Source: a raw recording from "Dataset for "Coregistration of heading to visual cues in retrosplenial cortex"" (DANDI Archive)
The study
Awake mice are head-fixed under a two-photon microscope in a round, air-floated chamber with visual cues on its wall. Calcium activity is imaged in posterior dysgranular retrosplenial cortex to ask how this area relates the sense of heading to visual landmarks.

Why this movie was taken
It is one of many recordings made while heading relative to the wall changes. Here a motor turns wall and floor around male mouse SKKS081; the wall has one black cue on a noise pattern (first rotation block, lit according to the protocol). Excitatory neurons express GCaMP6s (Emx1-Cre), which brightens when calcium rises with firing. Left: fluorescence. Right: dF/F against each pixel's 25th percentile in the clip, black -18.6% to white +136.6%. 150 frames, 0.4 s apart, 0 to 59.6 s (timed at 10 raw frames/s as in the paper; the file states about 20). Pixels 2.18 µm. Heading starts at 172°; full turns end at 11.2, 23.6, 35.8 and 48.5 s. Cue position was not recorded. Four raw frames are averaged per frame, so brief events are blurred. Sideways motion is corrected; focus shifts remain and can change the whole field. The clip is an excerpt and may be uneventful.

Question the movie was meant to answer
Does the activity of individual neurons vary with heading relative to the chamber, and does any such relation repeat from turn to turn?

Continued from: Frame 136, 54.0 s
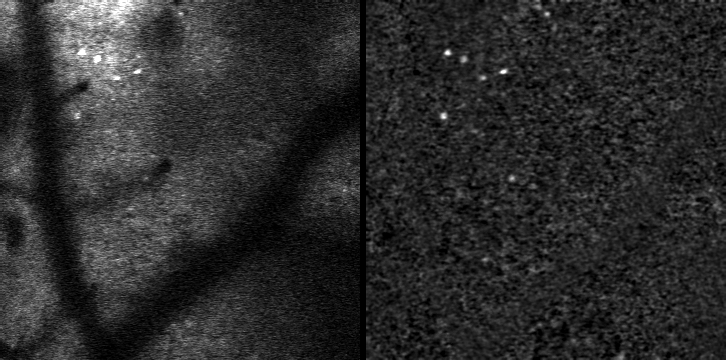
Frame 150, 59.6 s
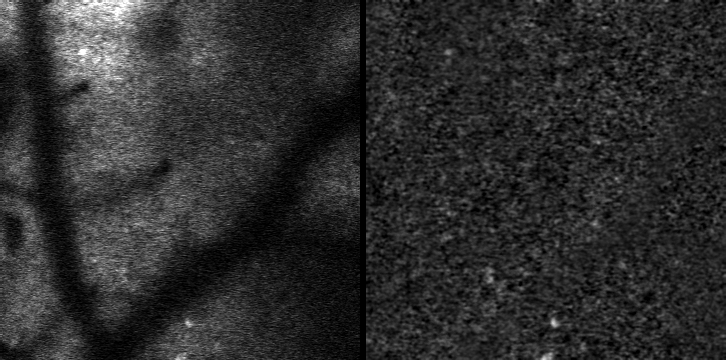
Firing passes through brief, mostly different sets of neurons and then dwindles as the chamber turns from about 160° to 320° into turn five. Few cells are active around 54.4-55.2 s (about 172-195°), close to the lulls of the earlier turns. The cell beside the upright vessel decays steadily and is nearly lost by 54.8 s, as GCaMP6s would after a burst. A neuron below the small oblique branch's tip is strong at 54.8 s, weak at 56.0 s and then gone. In the brightest tissue, dominance passes between close neighbours until little signal remains.

At 57.6 s (about 258°), a cell between the round dark patch and large vessel and another across that vessel near its lower bank are active; both sit exactly where cells fired at about 226-308° in turn four, a same-cell repeat on consecutive turns. A strong cell above the junction at the same moment has no earlier counterpart. At 58.0-59.6 s (about 271-320°), the other lower-bank neuron fires at the headings it used in turns two and three, having skipped turn four.

Individual activity clearly varies with time in each turn, and a few identified neurons repeat near the same heading, but missed turns, broad responses and second preferred headings keep reliable tuning of any one cell unproven.

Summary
Excitatory retrosplenial neurons fire here in small, changing sets while wall and floor turn about five times around a head-fixed mouse. Other work shows that this area is closely coupled to thalamic head-direction input (PMC10932540) and receives visual signals. Headings below are degrees from the start. On top of this cell-by-cell firing come shared surges, in which diffuse neuropil signal rises across the whole field: large at 2.0 s (66°) and 14.4 s (104°), smaller at 20.4, 34.0 and 47.6 s. More than 50 cells were active at 14.4 s and fewer than ten at the quietest moments (29.6 and 42.0 s). In turn three a pair above the vessel junction stayed active past 26.8 s, and one neuron dominated at 34.0-34.8 s. A denser set appeared at 42.8 s (202°), then broke up, leaving mainly the bright-tissue group by 47.2 s. Firing spread again and had dwindled by 59.6 s. Most fading, over about 0.5-2 s, fits calcium clearance; vessel outlines stay stable, so large focus shifts are unlikely, though small ones remain possible. No wave crossed the tissue.

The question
Yes for the population, only weakly for single cells. Across all ten pairs of turns, the set of active neurons resembles itself more at matching headings (within 30°) than at distant ones (over 120°). Shifting each turn by a random angle almost never gave so large a difference (p about 0.001), and among trial periods of 9-17 s the similarity is best at 12.0-12.5 s, the duration of a turn. A second recording from this mouse gave the same result. The effect is small. The clearest single-cell repeat is a neuron beyond the large vessel's lower bank, active near 275-295° in turns two, three and five (21.2, 33.2, 58.8 s) but silent there in turn four; it also fires near 65-70° in turns two and three and broadly in turn five. Two other cells repeat near 226-308° in turns four and five. Against simple tuning, the bright-tissue pair is active over very different spans, 104° at 14.4 s and 261° at 45.2 s, and the junction pairs of turns one, three and five are different neurons. Five turns, shared surges and any focus change locked to rotation limit the conclusion.

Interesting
1. The surges at 2.0, 14.4 and 47.6 s fall at 66°, 104° and about 335°, so heading does not set them. Arousal or running may recruit the whole patch. I am sure of the rise, unsure of its cause. Pupil and paw tracking, with a calcium-insensitive reference marker, would separate state from focus.

2. The lower-bank neuron fires at two headings roughly 210° apart. Bidirectional cells are known in rat dysgranular retrosplenial cortex, in a symmetrical two-compartment space (PMC6055052), but here there is one cue. Confidence is moderate in the double response and low in its meaning; recordings in darkness or with one versus two cues would test it.

3. Activity thins around 170-200° on all five turns (near 6.0, 18.0, 29.6, 42.0 and 55.2 s). Few neurons may prefer that view. Confidence is low, because other lulls occur near 290-340° and a second recording of this mouse shows no reliable lull. Moving the cue would show whether the lull follows it.

